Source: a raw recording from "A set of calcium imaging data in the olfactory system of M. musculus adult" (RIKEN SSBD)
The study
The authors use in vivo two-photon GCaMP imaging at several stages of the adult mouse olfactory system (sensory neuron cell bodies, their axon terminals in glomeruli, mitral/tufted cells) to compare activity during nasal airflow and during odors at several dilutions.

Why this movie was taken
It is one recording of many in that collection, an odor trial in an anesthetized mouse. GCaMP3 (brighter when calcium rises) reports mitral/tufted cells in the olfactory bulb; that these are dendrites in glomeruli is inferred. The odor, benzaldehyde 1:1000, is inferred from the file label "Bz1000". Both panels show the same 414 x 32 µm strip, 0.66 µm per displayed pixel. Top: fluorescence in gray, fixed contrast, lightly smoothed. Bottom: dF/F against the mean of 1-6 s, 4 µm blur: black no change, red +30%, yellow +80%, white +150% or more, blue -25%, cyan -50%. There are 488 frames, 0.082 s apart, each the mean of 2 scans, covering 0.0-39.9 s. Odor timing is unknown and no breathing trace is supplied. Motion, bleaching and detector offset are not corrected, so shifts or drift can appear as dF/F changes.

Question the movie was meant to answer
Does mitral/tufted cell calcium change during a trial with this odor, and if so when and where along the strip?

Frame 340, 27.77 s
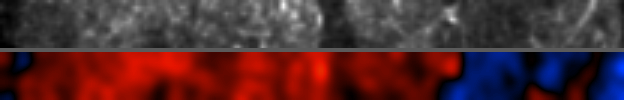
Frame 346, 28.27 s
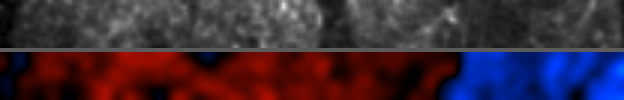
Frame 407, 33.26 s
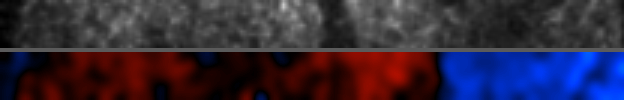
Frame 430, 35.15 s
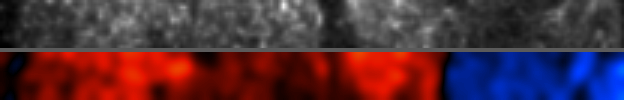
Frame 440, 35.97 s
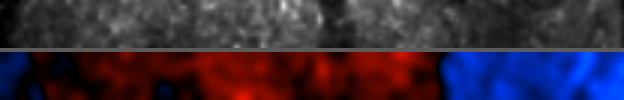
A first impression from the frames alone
The odor-excited territory stays below its starting calcium for about 12 s after the response. Seen: this is the only territory strongly excited. It crosses baseline at about 27.45 s, reaches about 20% below by 29.5 s and is still about 17% below at 39.90 s, while the other main stretches are at or above baseline. The low follows almost the same border as the excitation. Known: mitral/tufted cells can be suppressed after an odor, and GCaMP3 decays within about a second, so indicator kinetics cannot hold a low this long. Inference: resting calcium here includes tonic firing or transmitter release that is lost through sensory adaptation, after-hyperpolarisation or lingering inhibition. In the companion valeraldehyde trial a more strongly excited stretch dips only briefly, so the low may depend on odor or glomerulus rather than response size alone. Depth drift or absorption by blood in a dilated overlying vessel remain possible, but neither readily explains a glomerulus-like edge.

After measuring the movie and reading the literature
Odor-excited patch goes quiet after the odor
In one recording, a patch of mouse olfactory bulb that a smell had strongly excited then fell below its starting calcium level and lost most of its roughly 3-per-second resting rhythm, recovering only partly in the 12 seconds before the recording ended.

Mitral and tufted cells carry the olfactory bulb's output, and their dendrites fill glomeruli that each receive one class of sensory neuron. In this benzaldehyde trial one territory is strongly excited from about 16.5 to 27 s, then drops below its starting level. The decisive controls (blanks, a calcium-independent reference, a breathing trace, repeats) do not exist here.

The low is real in the pixels. The territory crosses baseline at 27.53 s, bottoms at -38% at 29.6 s and is still about -29% at the end; the colour panel, which keeps detector offset, shows about -20%. All 11 territory bins are low early and late, against 0 of 24 elsewhere. Neighbours are 18-33% up. Its border lies 4-6 µm from the excitation's. The recording ends before recovery.

A second measurement favours a neural cause. The whole strip carries a sharp rhythm near 3 Hz, presumably breathing or imposed sniffs. After the odor it shrinks to one fifth in the territory while mean fluorescence falls to two thirds, again in 11 of 11 bins and 0 of 24 others. Inert background, clipping, gamma and repeated frames do not explain it, nor does lateral movement. Averaging two scans per frame still samples 3 Hz about four times per cycle, equally everywhere. The territory's fine structure does change more than its neighbours' (0.77 against 0.91-0.93), and indicator nonlinearity may exaggerate the rhythm loss.

Several measurements narrow the claim. A dip follows excitation in 3 of 3 excited stretch-trials, but lasts over 10 s in only 1; in valeraldehyde, 0 of 16 excited-stretch bins are low by 34 s. There the left stretch, more strongly excited, ends above baseline. The middle stretch falls to 0.78 with a weakened rhythm before valeraldehyde acts, so local lows are not exclusive to the post-odor period. During benzaldehyde one neighbour's rhythm fell to about 0.6 with no fall in level.

My reading is that ongoing rhythmic activity was lost in the territory the odor had excited. Reduced sensory drive is the favoured but untested cause: suppression of these cells usually accompanies reduced glutamate, and habituation here has been attributed to the periphery. Local inhibition is not separable.

The kind of effect is known. A 2026 study of awake mice reports that glomeruli excited by an odor are suppressed afterwards, lastingly. What I did not find in print is the territory-limited rhythm loss. The probable source paper could not be opened and may plot this trial. This is one trial: a lead and a new case of a known phenomenon.

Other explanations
1. Local inhibition (periglomerular or granule) or mitral after-hyperpolarisation: about 25%. Fits restriction to one territory and is not separable from reduced input here; 12 s is long for intrinsic after-hyperpolarisation (inference).
2. Spontaneous or slow state change of one glomerulus that happened to follow the odor: about 15%. For: the pre-odor low in the valeraldehyde middle stretch. Against: fall starts directly from the odor decay, border is shared, and odor-excited stretches dip in both trials.
3. Depth or lateral movement: about 7%. Shifts of 2-4 px change the mean by at most 0.7%. Neighbours keep texture and 0.91-0.93 fine-structure correlation; the territory falls to 0.77, and its apparent shift reaches 1.75 px against 0.45 px on the left, so local tissue change is not strictly excluded.
4. Blood absorption: about 8%. Should scale level and rhythm alike; they fall to 0.66 and 0.20. Without a red reference it is not excluded as a contributor.
5. Bleaching, clipping, saturation, repeated frames: below 3%. No territory pixel clips low; 0.8% saturate during the odor; no repeated frames; the low partly recovers.
6. Normalisation or display: below 3%. Keeping gamma gives F 0.72, rhythm 0.22; bright pixels only give 0.66 and 0.20.
7. Field-wide change: neighbours rise, opposite sign.

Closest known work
- PMC13066794 (opened): nearest. Same: calcium in mitral/tufted glomerular dendrites; OFF patterns anticorrelated with ON because ON-responding glomeruli are suppressed afterwards, lasting seconds or, after repeated odor, the whole interval up to about a minute. My ON-to-late column correlation is -0.95 for benzaldehyde but +0.64 for valeraldehyde. Differs: awake mice, GCaMP6f, population vectors. Left as new: the rhythm loss confined to the territory, not reported in the passages I read.
- PMC8059884 (opened): suppressive MT responses usually come with reduced glutamate; favours reduced input. Its window ends 0.5 s after odor.
- PMC8474650 (opened): MT glomeruli with OFF responses, 2/500 with OFF increase then suppression; no case like this in the passages read.
- PMC4585128 (opened): 30 s odor lowers later responses for minutes, attributed to receptor-neuron adaptation; tests responses, not resting level.
- PMC13116878 (opened): resting glomerular calcium depends partly on airflow-driven receptor firing.
- PMC7198493 (opened): receptor neurons suppressed for seconds after mechanical stimulation, in OMP-null tissue; possible mechanism only.
- PMC3578271 (opened): odor-inhibited neuropil and continuously firing cells, during odor.
- PMC3027679 (opened): nasal airflow drives the bulb's respiratory rhythm.
- Patterson 2013 'odor afterimage' and Iwata 2017: seen only as citations.

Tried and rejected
- Lateral shift simulation: at most 0.7% effect.
- Defocus tests: neighbours unchanged, territory fine structure correlates less, 0.77.
- Uniform background as cause of rhythm loss: needs more than the darkest territory pixel holds.
- Clipping, gamma, repeated frames: none explains it.
- Response size as predictor of duration: fails; valeraldehyde odor-to-post correlation is -0.23 early and +0.64 late.
- Low only after excitation: not upheld; a pre-odor low occurs in the valeraldehyde middle stretch.
- Linear recovery extrapolation gives 81-120 s, too far outside the data to use.
- Registration of the left stretch in valeraldehyde gave a nonsense -134 px; ignored.
- PMC8127944 and PMC8275716: nothing on this in the passages read.

